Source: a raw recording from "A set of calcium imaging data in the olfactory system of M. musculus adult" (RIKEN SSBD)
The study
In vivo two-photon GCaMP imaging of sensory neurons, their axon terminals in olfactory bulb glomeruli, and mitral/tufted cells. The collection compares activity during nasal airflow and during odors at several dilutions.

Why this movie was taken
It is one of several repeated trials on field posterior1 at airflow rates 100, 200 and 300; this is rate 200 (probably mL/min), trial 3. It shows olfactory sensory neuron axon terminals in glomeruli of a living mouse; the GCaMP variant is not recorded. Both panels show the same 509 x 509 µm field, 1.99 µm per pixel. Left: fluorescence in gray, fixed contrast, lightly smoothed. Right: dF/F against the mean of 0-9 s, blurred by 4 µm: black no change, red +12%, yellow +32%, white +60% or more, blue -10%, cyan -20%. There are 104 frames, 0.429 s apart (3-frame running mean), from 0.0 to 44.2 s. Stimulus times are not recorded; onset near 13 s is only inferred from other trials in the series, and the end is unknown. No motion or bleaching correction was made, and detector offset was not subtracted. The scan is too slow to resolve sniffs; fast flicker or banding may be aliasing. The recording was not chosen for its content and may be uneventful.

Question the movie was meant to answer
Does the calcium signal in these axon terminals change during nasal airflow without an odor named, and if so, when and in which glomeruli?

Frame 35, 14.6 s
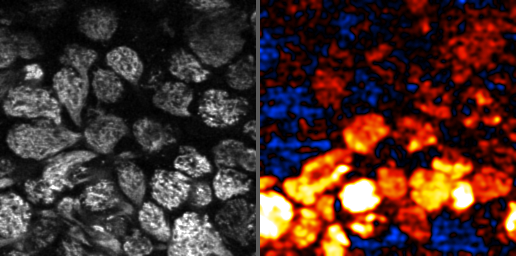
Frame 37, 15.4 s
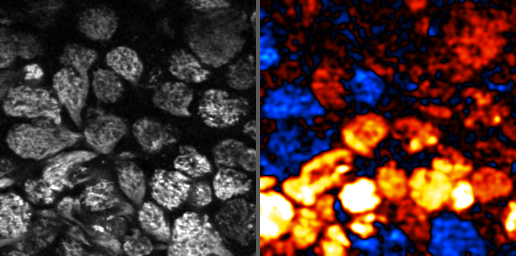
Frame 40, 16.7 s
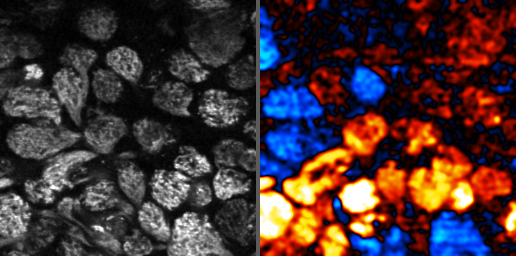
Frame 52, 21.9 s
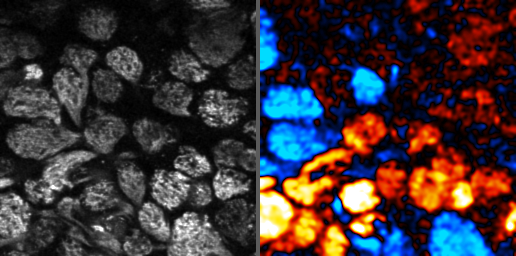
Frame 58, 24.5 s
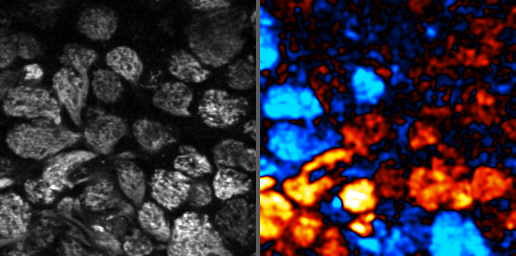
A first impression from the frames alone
Receptor-specific loss of presynaptic calcium that builds slowly and outlasts the airflow response. Seen: from about 14.6 s these glomeruli fall below baseline inside sharp glomerular borders, reach nearly 20% below by about 21.9 s, and remain near 10% below at 33-35 s, when most excited glomeruli are at baseline. The upper-left tapered glomerulus, lying between two of them, does not fall. Known: sensory axons have ongoing activity and receive presynaptic GABA-B and D2 inhibition. Inference: airflow may remove tonic sensory drive from some receptor groups, or local inhibition may be targeted to them. Recovery is slower than calcium clearance or GCaMP kinetics alone would explain. Four of the five lie together on the left and one is isolated near responders, so neither simple distance from responders nor one shared inhibitory pool fits well.

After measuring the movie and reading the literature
Airflow dims some smell-input glomeruli, with slow recovery
In one imaged field of a mouse's olfactory bulb, five receptor-specific clusters of nerve endings lost calcium glow during nasal airflow in all six recordings checked, and four of the five took roughly 10-17 seconds to recover; the cause is untested.

Olfactory sensory axons sharing a receptor meet in one glomerulus, so a calcium change filling one glomerulus reports one receptor population. The tests that would settle the cause (epithelium imaging, receptor block in the bulb, filtered air, no-airflow trials, a calcium-insensitive dye) cannot be run here. What follows separates what is seen from what is inferred.

Seen: five of five named glomeruli fall during airflow in six of six movies of one field. In the main movie they reach -20 to -35% by 21-23 s while controls stay within 1%. Segmentation finds 7 of 36 regions suppressed in all four rate-200 trials and none in a pre-stimulus null. The tapered upper-left neighbour is spared in the main movie, but dips 5-7% in two others.

It is unlikely to be movement, focus or processing. Shift is at most 0.3 pixel, fine texture is kept, and neither gamma nor saturation creates it. A three-frame average cannot make a ten-second dip.

Recovery splits the group. Four glomeruli recover with time constants of 10-17 s at rate 200, the round one in 4-6 s, while excited glomeruli clear in about 1-2.4 s. The late residual shrinks to -3 to -14% in the slow group once control drift is removed. The fall itself is only modestly slower than clearance.

Cause: I fitted two models at rate 200 and predicted the other rates. A constant drop beats low-passed visible excitation in five of five glomeruli at rate 300, but in only three of five at rate 100. The left-edge and tapered-left glomeruli relax there as excitation wanes, which speaks for a link to excitation. The round one is equally suppressed at all rates. Distance to responders does not matter. A fibre-like bundle dims in six of six movies, hinting at loss before the terminals, though its identity is inferred. Reduced tonic sensory drive is my leading reading (about 45%); selective presynaptic inhibition (32%) and volatiles in the air (15%) stay open, and the five may not share one cause.

The source is probably Iwata et al. 2017, Neuron, which could not be opened; its Fig. 1D may show these dips. The nearest opened paper, PMC7335155, reports inhibitory odor responses in sensory glomeruli. PMC13116878 describes basal glomerular activity altered by nasal airflow. What may remain new is a sustained decrease with airflow and no named odor, with slow recovery. I rate it a new case of a known kind.

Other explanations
1. Presynaptic GABA-B/D2 inhibition selective for some glomeruli: 32%. For: half-fall is 1-2 s after responder onset; two of five follow visible excitation at rate 100; a low-passed excitation model fits rate 200 with R2 0.96-0.98. Against: poor prediction for the round glomerulus at other rates (R2 0.60 and 0.45); a fibre bundle also dims. Distance to responders does not distinguish suppressed from other regions (p=0.98), which is neutral for a selective circuit. Responders outside the field are unseen. Mixed causes across the five are possible.

2. Volatile effect: delivered air contains an inverse agonist or removes a tonic ambient odor: 15%. For: slow recovery. Air composition unknown; not testable here.

3. Focus, motion or blood flow: 4%. Against: shift at most 0.3 px, texture conserved, opposite-sign neighbours. No second fluorophore, so not formally closed.

4. Bleaching or baseline drift: 2% for the dip, but it adds to the late residual: controls are -6% late in 300_3.

5. Display, averaging or excerpting: 2%. The 3-frame running mean can smear timing by about 0.4 s, not create a 10-s dip. Gamma alters depth only. Unsubtracted detector offset would change percentages, not sign. The dips are in the gray panel and in every movie, so the choice of trial did not produce them.

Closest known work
Nearest opened: PMC7335155, Zak 2020: GCaMP3 in sensory axon terminals and somata; inhibitory responses noted, more easily detected in glomeruli than in cell bodies. Same: sensory terminals going below baseline. Differs: odors under constant airflow. What may be left as new: sustained decreases with airflow and no named odor, with slow recovery in four of five glomeruli.
- PMC13116878 (opened): glomerulus-specific basal activity partly from spontaneous and airflow-evoked sensory firing, lowered by plugging a nostril; says graded decreases are possible. Differs: Twitch-2B in axons and bulb cells together, minutes to hours.
- PMC6597857, Short and Wachowiak 2019 (opened): clean-air inhalation suppresses 21 of 231 superficial tufted and 2 of 89 mitral cells. Differs: postsynaptic, phasic.
- PMC5676773 (opened): odor-evoked inhibition of basal receptor firing in Drosophila; cites mammalian cases.
- PMC7378796 (opened): sniff-locking of sensory terminals; no sustained decrease in passages read.
- PMC9352350 (opened): no decrease in sensory glomeruli found in passages read.
- Inagaki, Iwata, Iwamoto and Imai 2020, 'Widespread inhibition, antagonism, and synergy in mouse olfactory sensory neurons in vivo' (citation only in a check, not opened): odor inhibition, judged from the title.

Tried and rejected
- Focus or motion: registration, texture regression and between-trial comparison do not support it.
- Colour scale, gamma, saturation: not the cause.
- 'Suppression is independent of excitation in all five': rejected by my own test; 3 of 5 at rate 100.
- Averaged suppression 'deepens' at rate 100: true from 14.5-15.5 to 21-23 s, but hides that left-edge and tapered-left relax during airflow.
- A power-law link to excitation did not rescue the excitation model, except slightly for left edge.
- Distance to responders: no difference, p=0.98.
- Slow recovery in all five: rejected, the round one recovers with tau 3.6-6 s.
- Slow build-up as a separate process: weak.
- Tapered-left recovery at rate 100 (47±13 s) not used; left-edge there is 26 s.
- After control subtraction the late residual at rate 200, round glomerulus excluded, is only -3 to -14%; in 200_1, -3 to -8%.
- A spot at x33,y72 falls about 12% after airflow at rates 100 and 200 (less in 200_1); not pursued.
- PMC7443284 could not be opened.

